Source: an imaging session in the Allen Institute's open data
# VIP interneurons that ramp to a missing picture at rest, but not on the run

When a picture drops out of a steady series of flashes, the VIP interneurons of mouse visual cortex build up activity until the next one arrives. This ramp is often read as a sign that the cortex expected something. In the mouse described here, 58 of 60 VIP cells produced it while the animal sat still. While the animal ran, the same cells were far more active, and their shared ramp disappeared. They became much better at something else: signalling which picture was repeating.

The cells of primary visual cortex also differed by depth. Those nearest the brain surface joined a run nearly three seconds later than the cells beneath them, and their ramp tripled over the hour.

## The circuit and the experiment

VIP cells are inhibitory neurons named for a peptide they make, vasoactive intestinal peptide. Other work has shown that they mainly inhibit somatostatin interneurons, which in turn inhibit the dendrites of excitatory pyramidal cells. Active VIP cells can therefore lift a brake on the cortex. Somatostatin cells inhibit them back, so the two groups compete. Running excites VIP cells, partly through acetylcholine (Fu et al., 2014), while high-contrast patterns tend to suppress them (Millman et al., 2020).

Experience matters too. Novel pictures drive VIP cells, whereas familiar pictures suppress them and leave them ramping in the gaps (Garrett et al., 2020). This six-month-old male was probably between those stages. It had learned to report picture changes with one set of photographs and had seen the present set of eight in only one earlier session. On this day the reward spout was withdrawn, and it simply watched.

For an hour, a picture appeared for a quarter of a second, followed by half a second of grey. Each picture repeated about a dozen times before another replaced it. There were 354 such switches and 181 omitted flashes. Five minutes of grey came before and after, and a short repeated film ended the session. The mouse ran on its wheel for about a quarter of the hour, averaging 13 cm/s, and was fully still for about two thirds.

Two-photon calcium imaging followed 55 VIP cells in primary visual cortex (V1): 22 at a depth of 79 µm, 16 at 154 µm and 17 at 225 µm. Five more lay at 296 µm in the neighbouring lateromedial area (LM). Activity below means fluorescence as a percentage above each cell's quiet baseline, and changes are in percentage points. "Estimated firing" is inferred from the fast rises in that signal. Shading and error bars show standard errors unless noted.

## 1. The shared ramp belongs to the resting animal

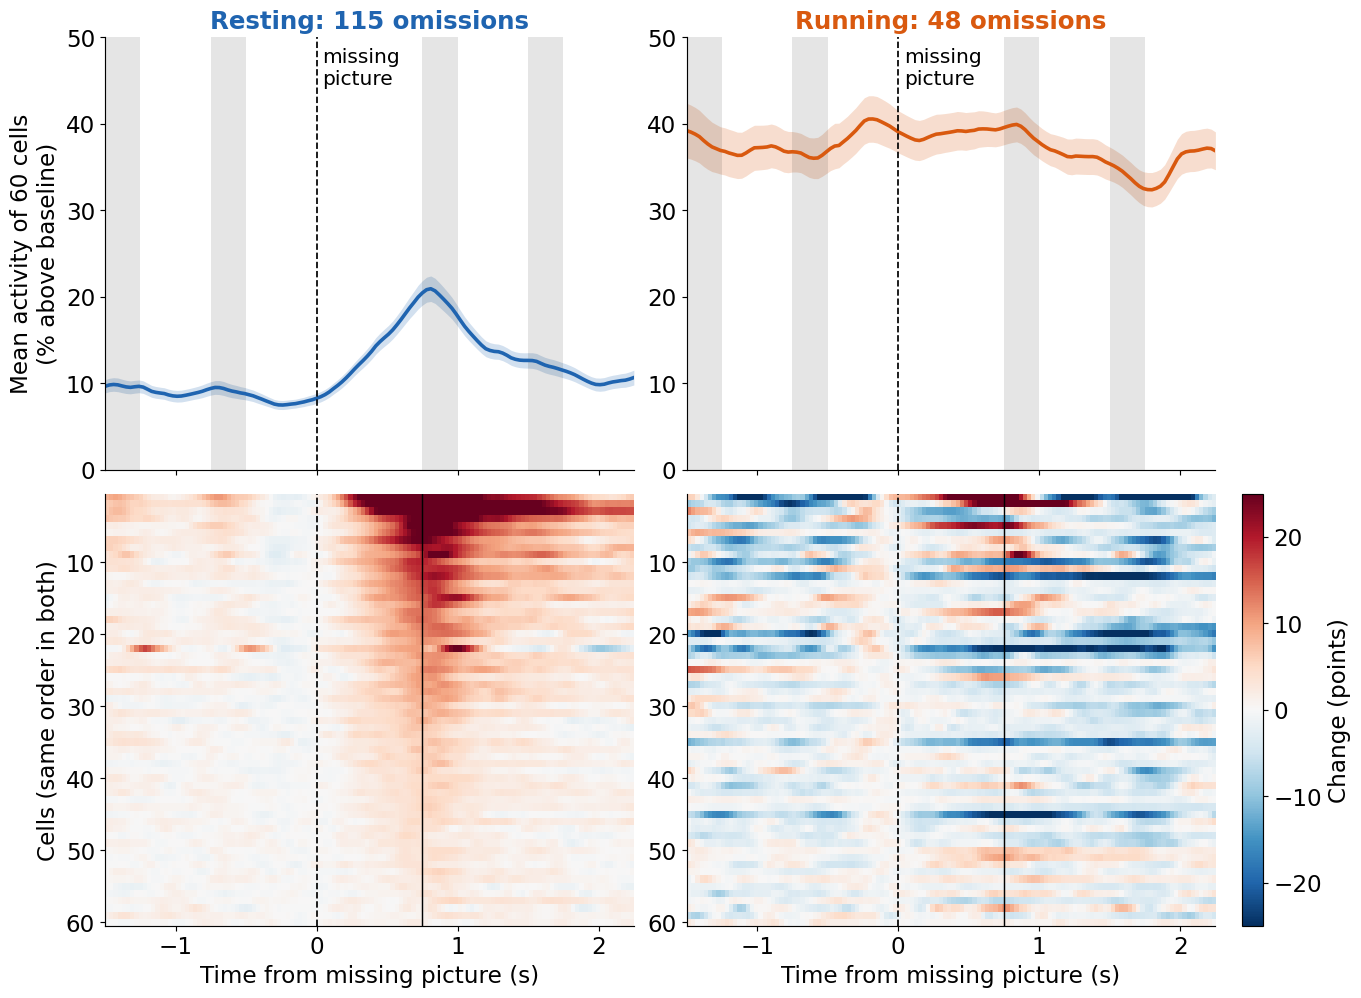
*Top: mean activity around an omitted picture; grey bars are pictures that were shown. Bottom: each cell's change, ordered by its ramp at rest. The solid line marks the picture's return.*

At rest, an omission took the population from 8% to a peak of 21%, reached just as the next picture cut it off. Averaged over the end of the gap, the rise was 10.5 points (95% confidence interval 8.5 to 12.5). It appeared at every depth and after all eight pictures, without accompanying wheel, eye or brain movement. Its size varied greatly: the largest fifth of the ramps supplied 54% of the total. V1 and LM tended to ramp strongly on the same occasions (correlation 0.62), which suggests a shared influence.

Running raised the cells' ordinary level from 8% to 37%. An omission then changed it by −0.2 points (interval −2.8 to 2.5). Measured from an earlier starting point the change was 2.3 points, still indistinguishable from zero, so a small residual ramp remains possible.

The flat average hides a split. During running, seven cells still rose and eight fell. The cells that normally gave a burst just after each picture tended to fall most, as if they had simply lost that input. The two cells with the largest resting ramps kept more than half of their rise, but among the others the resting ramp did not predict which way a cell went.

The running cells had not hit a ceiling. The 20 cells least excited by running ramped by 6.6 points at rest and by zero on the run. About ten omissions in each state happened to begin with the population near 21%. From there it climbed 13.5 points at rest but 3.4 during running, hardly more than around ordinary flashes. And when the film began, in the middle of a run, the population briefly reached 128%.

## 2. Running changes when the cells fire between pictures

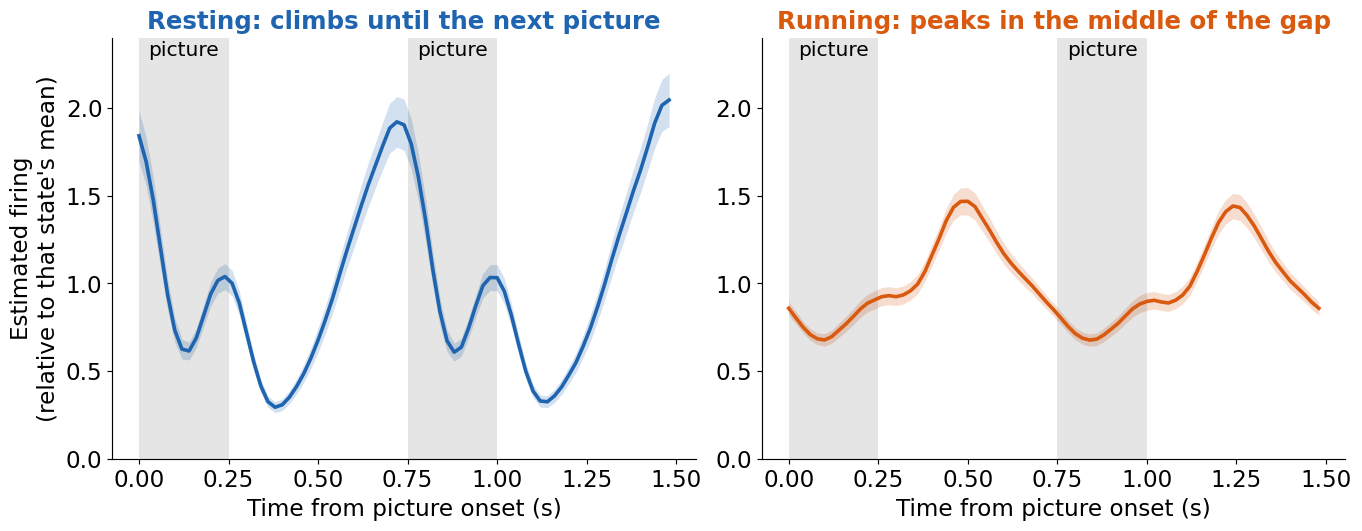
*Estimated firing across two ordinary flashes, scaled to the mean of each state. The running mean was about ten times the resting mean.*

The ordinary half-second gaps suggest why the ramp vanishes. At rest, each picture pushed firing down, apart from a small bump near its end. Firing was lowest about 0.13 s after the picture went off, then climbed more than sixfold until the next picture arrived. Of the 60 cells, 42 peaked at about that arrival. An omission let the climb continue, to roughly six times its usual peak.

During running, firing peaked 0.25 s after the picture went off and was already falling when the next one came. Only 16 cells still peaked around the next arrival, while 33 peaked in mid-gap. The early peak held in both halves of the hour and for seven of the eight pictures. The exception was the picture that suppressed the cells most, after which the peak stayed late.

A plausible mechanism is recovery from inhibition. Each picture would leave behind a suppression, perhaps through somatostatin cells, that resting VIP cells need more than a second to escape. With the extra excitation of running, they would escape within a quarter of a second, overshoot briefly, and have nothing left for a longer gap to release. This account needs no expectation. It agrees with electrode recordings in which visual cortical neurons ramped straight through the moment of an omitted picture (Nitzan and Buzsáki, 2025).

The long grey periods partly support it. After the first minute of the closing grey screen, resting cells settled at 20%, close to the omission peak and twice their level in the last five minutes of pictures. The continuous film held them below 5%. Running cells gained nothing lasting from prolonged grey (29% at the start of the session and 38% once settled at the end, against 37% with pictures).

Other observations fit less well. Resting cells reached only 11% on the opening grey screen, and the omission ramp was still rising steeply when it was interrupted. In the first minute or so of the closing grey, activity was far above its settled level: about 36% at rest, and 64% during a run that had just begun. Recovery may therefore overshoot for much longer, or an expectation signal may add to it. Because the flash rhythm never varied, this session cannot decide.

## 3. Each picture sets a level for the whole population

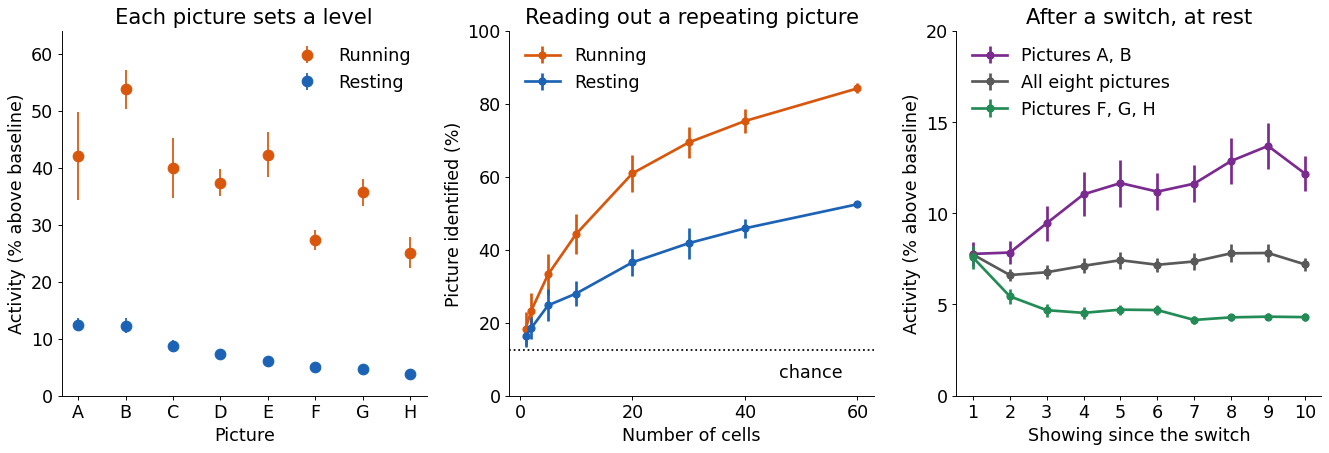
*Left: activity during repeats of each picture, lettered by rank at rest. Middle: how often the picture is identified correctly from its third showing onward; bars show the spread across random sets of cells. Right: activity at rest after a switch.*

On only their second day with these pictures, a minority of cells behaved like the picture-driven VIP cells reported for novel scenes in mice performing the task. At rest, picture B excited roughly a quarter to a third of them, but no other picture excited more than a handful. During running, suppression by a picture was about twice as common as excitation.

Yet the cells cared a great deal about which picture was repeating. Their sustained level, across flash and gap together, depended on the picture in 53 cells at rest and 50 during running. At rest the population ranged threefold, from 4.0% under picture H to 12.5% under picture A. During running it ranged from 24% to 53%, in a broadly similar order (correlation 0.81). Pupil size, speed and time in the session did not account for these differences.

Resting cells largely agreed with one another. Picture A or B was the favourite of 51 cells, and H was the least effective for 36. The two favourites worked in different ways: B excited some cells directly, while A permitted a large climb in the gap that followed it.

Such agreement suggests a common input whose strength depends on the scene. A picture that strongly recruits local somatostatin cells could hold down all nearby VIP cells together. This is a guess, since neither those cells nor the pictures' local contrast were measured. It would mean that the scene itself helps set how much disinhibition a patch of cortex receives.

## 4. Running cells tell the pictures apart better

During running the agreement loosened. The typical correlation between two cells' picture preferences fell from 0.65 to about 0.3. Each cell's own preferences remained nearly as repeatable between the halves of the session (0.64, against 0.73 at rest), so the cells had become more individual without becoming much less reliable.

That made them informative. Once a picture was repeating, the 60 cells' activity over one flash and gap identified it 83% of the time during running and 53% at rest, on sequences the readout had not been trained on. Chance is 12.5%. During running, one cell gave 19%, ten gave 46% and twenty gave 60%. Twenty cells in the running mouse thus outperformed all sixty in the resting mouse.

This signal built up over several flashes. The same readout was at chance on a picture's first showing and reached full accuracy at about the fifth. The change in activity caused by a first showing alone identified the picture about 42% of the time during running and 29% at rest.

The information lay in the pattern across cells. Their average alone gave only 20 to 24%, and pupil, gaze and speed together gave 12 to 15%. More than a second after the last picture, near the end of an omission, the pattern still identified that picture 58% of the time during running and 37% at rest. Slow decay of the calcium signal probably explains much of this persistence, since estimated firing during the omission gave only 20 to 25%.

Behaviour took far fewer cells to read. A single cell distinguished running from rest 69% of the time, five cells about 90%, and all sixty 98%.

One explanation is that running brings the cells close enough to threshold to express their individual inputs from tuned pyramidal neighbours. At rest, mostly their shared release from inhibition would show through. Stronger signals are also easier to measure, but most of the advantage remained when the running signals were shrunk to resting size against the same noise.

## 5. After a switch, the cells settle slowly to a new level

A picture switch, the event this mouse had been trained to report, barely moved the resting cells. It added 0.9 points relative to a repeat, less than a tenth of the omission ramp, and reliably excited seven cells. During running it added about 3 points and excited 20. In both states that was about a tenth of the ongoing activity. The response to a new picture therefore survived running, while the shared response to an absent one did not.

The larger change at rest came over the following showings, and its direction depended on the picture. After a switch to A or B, activity grew from 8.0% over the first two showings to 12.2% over the fifth to ninth. Estimated firing nearly doubled, so the growth was more than accumulating calcium. After a switch to F, G or H, activity instead sank to its low level by the third showing. Averaged over all eight pictures it stayed between 7% and 8%, so repetition as such did not raise it.

Part of this slow settling was carry-over from the previous picture. At rest, that picture's influence was detectable in fluorescence for three or four showings, but clear in estimated firing only for the first.

VIP cells are known to grow more active during sustained stimulation (Heintz et al., 2022). Here only the two most effective pictures produced clear growth. A plausible cause is that the inhibition evoked by a picture adapts over several repeats. For weakly suppressive pictures that would be enough to free the cells, while strongly suppressive ones would keep them near silence.

## 6. The shallowest V1 cells join a run weakly and late

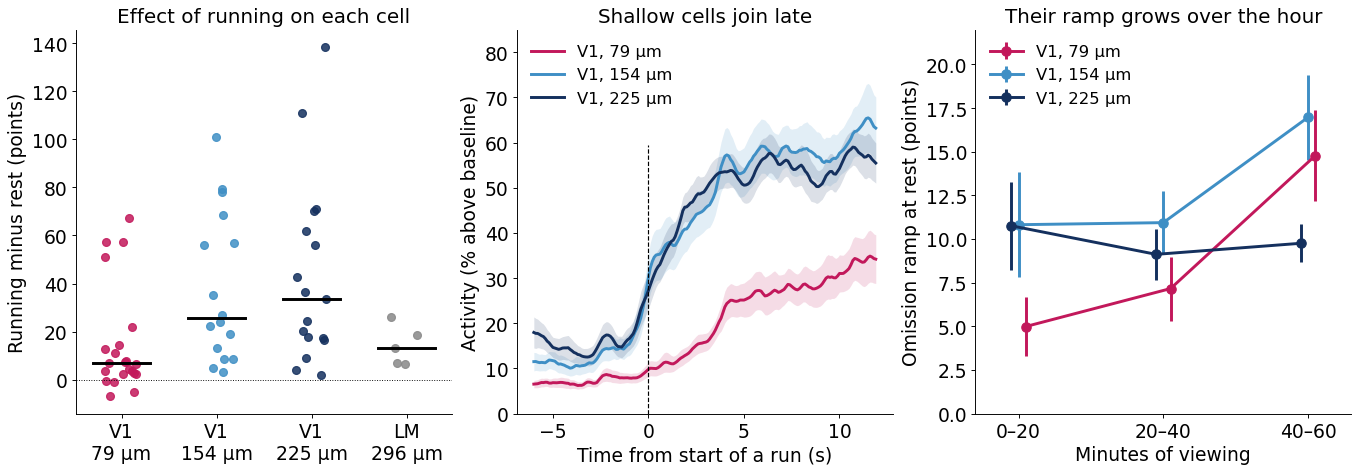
*Left: each dot is a cell and each bar a median. Middle: the average of 28 starts from rest. Right: the omission ramp in each third of the hour.*

Running excited 54 of the 60 cells, but unequally. The median gain was 7 points at 79 µm, near the border of layers 1 and 2, against 27 points in the two deeper V1 planes. The shallow cells were not simply unresponsive: their omission ramp at rest averaged 9.8 points, the same as at 225 µm.

They were also slow. Deeper V1 cells began rising about half a second before the wheel turned, as the pupil widened, and were halfway to their running level 0.8 s after it started. Shallow cells took 3.5 s. The delay (confidence interval 1.2 to 3.6 s) also appeared in estimated firing, and among cells with similarly sized responses. Each depth was a single field of view, however, and the pattern did not extend to LM. Its five cells, the deepest of all, gained only about 12 points and took two to three seconds to get halfway.

Two cells were suppressed by running, both in the shallow plane. Each dimmed at 25 of the 28 starts, and each ramped to omissions at rest. Only one showed a consistent fall in estimated firing, so a small shift of focus could contribute in the other.

Molecular identity offers a possible reason. Bugeon et al. (2022) found that most VIP types are more active during running, but that a putative layer 1 type does the opposite. They also linked such differences among interneurons to their acetylcholine receptors. The shallow plane may contain some of these cells, along with others that running reaches only indirectly. If so, disinhibition would develop in stages over the first seconds of a run. The cells' subtypes were not identified here.

## 7. The shallow cells' ramp grows over the hour

A response to a repeated, unrewarded event might be expected to fade. In the shallow cells the resting ramp instead grew from 5.0 points in the first twenty minutes to 14.8 in the last twenty, and all 22 cells increased. At 154 µm it grew, less reliably, from 10.8 to 17.0. At 225 µm it did not grow (10.8, then 9.8). The five deep LM cells rose from 3.9 to 10.2, so depth alone is not the rule.

Optical drift is unlikely to explain a tripling. The shallow cells brightened by only a tenth relative to the background, and their activity during running changed only from 20% to 23%. The trend also held after allowing for pupil size and picture. The cells at 225 µm dimmed by nearly a fifth, which may have hidden some growth there.

The change was not confined to omissions. Resting firing in the ordinary gaps rose in every plane, fivefold in the shallow one. Resting cells were also about twice as active on the closing grey screen as on the opening one, with no pictures present.

The simplest guess is that the resting cells slowly became more excitable, through a change in internal state that the pupil does not reveal. Because ramps are known to be stronger for familiar pictures, growing familiarity with the new set could also contribute.

## What this suggests about the circuit

In this mouse, VIP activity looked like a balance between excitation tied to running and a suppression that depended on the picture. At rest the cells acted largely together, held down by most flashes and rising when the screen stayed blank. During running they rebounded early and differed from one another enough to identify a repeating scene.

The loss of the ramp during running should not be assumed general. In mice performing the task, Garrett et al. (2020) saw the ramp both when the animals ran and when they were still. The sharp dependence seen here may belong to passive viewing, to half-familiar pictures or to this animal. Running also came with a pupil a third wider, so movement and strong arousal cannot be separated. What the session does show is that the same VIP cells, viewing the same pictures, can look mainly like a ramping population in one minute and mainly like a picture-coding population in the next.

